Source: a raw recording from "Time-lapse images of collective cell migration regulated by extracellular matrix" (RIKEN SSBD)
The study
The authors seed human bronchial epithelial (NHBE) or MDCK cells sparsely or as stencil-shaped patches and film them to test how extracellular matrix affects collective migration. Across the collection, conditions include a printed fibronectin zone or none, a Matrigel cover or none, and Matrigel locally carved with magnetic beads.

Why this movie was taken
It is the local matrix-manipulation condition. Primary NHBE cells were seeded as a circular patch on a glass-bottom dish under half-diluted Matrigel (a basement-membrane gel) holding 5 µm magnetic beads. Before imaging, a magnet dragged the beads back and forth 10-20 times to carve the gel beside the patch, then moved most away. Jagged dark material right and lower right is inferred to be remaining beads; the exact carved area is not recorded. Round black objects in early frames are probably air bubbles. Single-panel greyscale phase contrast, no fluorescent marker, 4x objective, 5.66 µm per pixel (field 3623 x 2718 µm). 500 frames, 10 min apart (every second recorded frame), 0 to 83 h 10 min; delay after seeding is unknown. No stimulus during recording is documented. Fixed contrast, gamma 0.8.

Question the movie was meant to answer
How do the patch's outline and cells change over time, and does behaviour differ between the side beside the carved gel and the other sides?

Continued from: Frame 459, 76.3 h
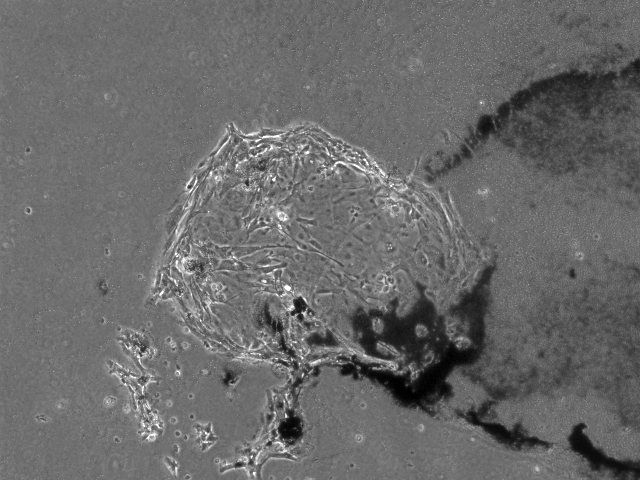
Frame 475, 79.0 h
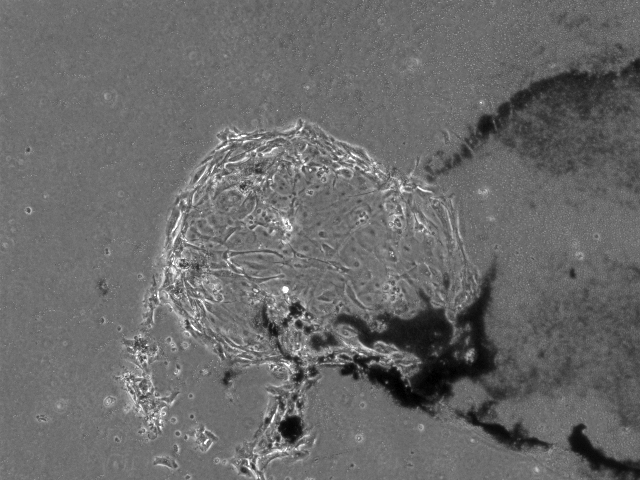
The colony shifts as a body toward its lower rim and the bead mass rather than shrinking, and a few gripping points resist and become links. Cells stream that way at about 10 µm/h, faster beside the beads, while the covered area stays almost constant. The top peak holds until about 78.2 h, then collapses into a blunt corner. The flank below draws in roughly 40-80 µm, leaving a thin cellular strand that reaches almost to the larger outlying clump, part of which shifts inward. Probably the stream and rim tension together overcome the peak's grip, while cells on both sides of the gap reach toward each other.

On the manipulated side, upper-lobe cells lengthen into bands that converge on the bead mass. The corner I saw holding now slides roughly 120-140 µm down along the beads, leaving a horn of them behind. One oval body joins others near the outer arc by 78.2 h, and a narrow cellular process from the lobe reaches down to them by 79.0 h. This weakens my reading that the bodies were isolated: cells are probably linking through loosened gel, still inside the arc.

The lower tether's fork draws together, yet its bead ball hardly moves.

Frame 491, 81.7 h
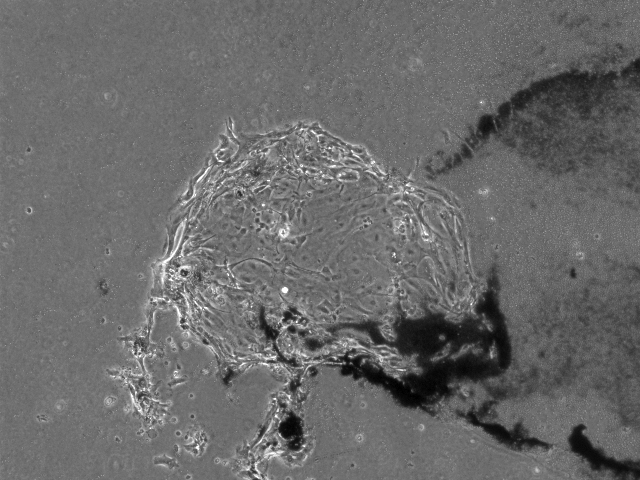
The colony keeps streaming toward its lower rim and bead mass, at about 13 µm/h, and gathers its rim tension onto fewer strong grips. On the side toward the outliers, rim and inner cells turn to radiate from one dense focus, clearest by 81.2 h, while elongated cells above it form a tight bundle. From about 80.8 h, a spike extends roughly 50 µm beyond the upper rim. Both probably mark adhesions resisting actomyosin pull, though outward crawling could make the spike. The strand toward the larger outlying clump straightens and continues through that clump's thinned upper part, as a load-bearing link would.

On the manipulated side, the beads' outer margin moves out roughly 100 µm beside the enclosed bodies, steadily through the interval, as those bodies lengthen into parallel streaks. They are probably cells spreading in loosened gel and pushing it outward, with the stream crowding in behind. The process I called a link disappears by 80.3 h, broken or hidden by beads. A round body appears just outside the mass at 80.8 h, perhaps an emerging cell, but no stream follows; the upper lobe only rounds out slightly.

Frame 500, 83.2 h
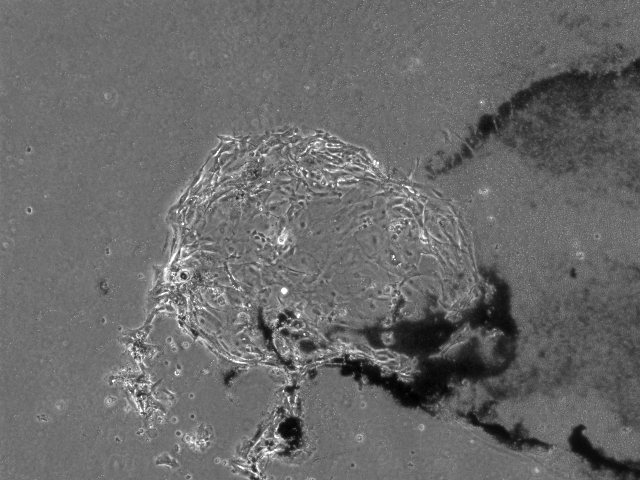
The colony ends the movie still tethered, pushing locally at the manipulated boundary while the rim slips from weaker grips elsewhere. The upper spike shortens from about 82.2 h and sinks into a blunt corner by 83.0 h, and the rim toward the bead-ball tether smooths inward, leaving a bead clump behind. Probably actomyosin tension exceeds adhesion at both points, and cells still streaming toward the lower rim at about 10 µm/h draw the top down. The dense focus and its link to the larger outlying clump hold, so they remain the stronger anchorage.

On the manipulated side, pointed cells at the lobe's lower corner press roughly 50-60 µm into the bead horn. Within the mass, long cells line the edge of a pocket that opens mostly between 82.3 and 83.0 h, while the outer margin bulges by about 20-70 µm, most beside the horn. They are probably displacing beads with loosened gel, though beads clumping by traction could also open it. Over 83 h, then, cells repeatedly reshape this side and its front ends roughly 500 µm farther out, well beyond the gains elsewhere. They hold that ground as a connected lobe, without visibly streaming away through it.

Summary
Bronchial epithelial cells behave here as a contractile, shape-shifting collective that repeatedly moves as one body. At 0 h they form a crowded disc about 1.1 mm across. By 2.3 h many have become spindles, and until about 11 h most of the sheet streams toward the bead side at roughly 20 µm/h; gaps open inside from about 3 h and close by about 16 h. The stream stalls by 17 h against the bead line and reverses from about 18 h. From about 28 to 52 h the colony turns by roughly 30° in one sense, fastest near 46 h. Weaker streams follow, toward the top at 61-71 h and toward the lower rim after 76 h. These shared movements explain much of the edge's retreat and return: the flank away from the beads retreats by 17.7 h, refills by 28 h, and splits and heals again by about 53 h. From about 45 h, long cells concentrate in a rim around a thinly spread, flat-celled centre, clearest at 71.2 and 83.2 h. The rim's taut arcs between pointed corners suggest actomyosin tension held by a few adhesions. Outlying clumps spread, gather and become tethered to the colony, one from 64.0 h and the larger from about 79 h. By the end the colony covers about twice its starting area.

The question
The movie answers this partly. The outline changes from a disc to a tense, asymmetric oval, while crowded cells become rim-aligned spindles around flat cells. From 0.0 to 83.2 h, the front beside the beads advances roughly 500 µm net, against about 50-170 µm elsewhere. No cells visibly stream away, but a lasting net bias exists, built mostly after 38.7 h as a tethered lobe. It is not steady pursuit: the sheet streams toward the beads early, away from them at about 18-34 h, and then mostly turns or shifts along them. Its cause remains open. The carved area is unrecorded, beads hide cells, the sparse lobe was there at 0 h, outlying cells complicate the opposite side, and this is one colony without an uncarved control.

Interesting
1. The colony turns while rim cells align tangentially around a flat centre (28-83.2 h). Freely growing T84 gut epithelial colonies also rotate, with elongated edge cells, but keep one direction (PMC9943890); this colony reverses. The rim could be a supracellular contractile cable, or cells crawling along the edge. Turning and alignment are clear; tension is inferred. Laser-cut the rim and measure recoil, image myosin and E-cadherin, and inhibit ROCK while tracking rotation.

2. The colony and outlying clumps reach one another (64.0 h, 79.0-83.2 h). Cells may sense each other through strained matrix, or attract chemically, or meet by chance. The links are clear; attraction is not. Track labelled collagen IV or laminin fibres and embedded particles, cut the gel between clumps, and compare with inert beads placed at the same distance.

3. Beads and probably attached gel move with the cells. The bead line stays still until cells reach it at about 10-12 h and then bows outward by 100-200 µm; a spike is drawn inward (18-45 h), and later the mass bulges outward (47-83.2 h). Cells may remodel matrix by both pushing and traction. The displacement after contact is clear; the mechanism is uncertain. Use fluorescent Matrigel with 3D imaging, with and without myosin or metalloproteinase inhibitors.

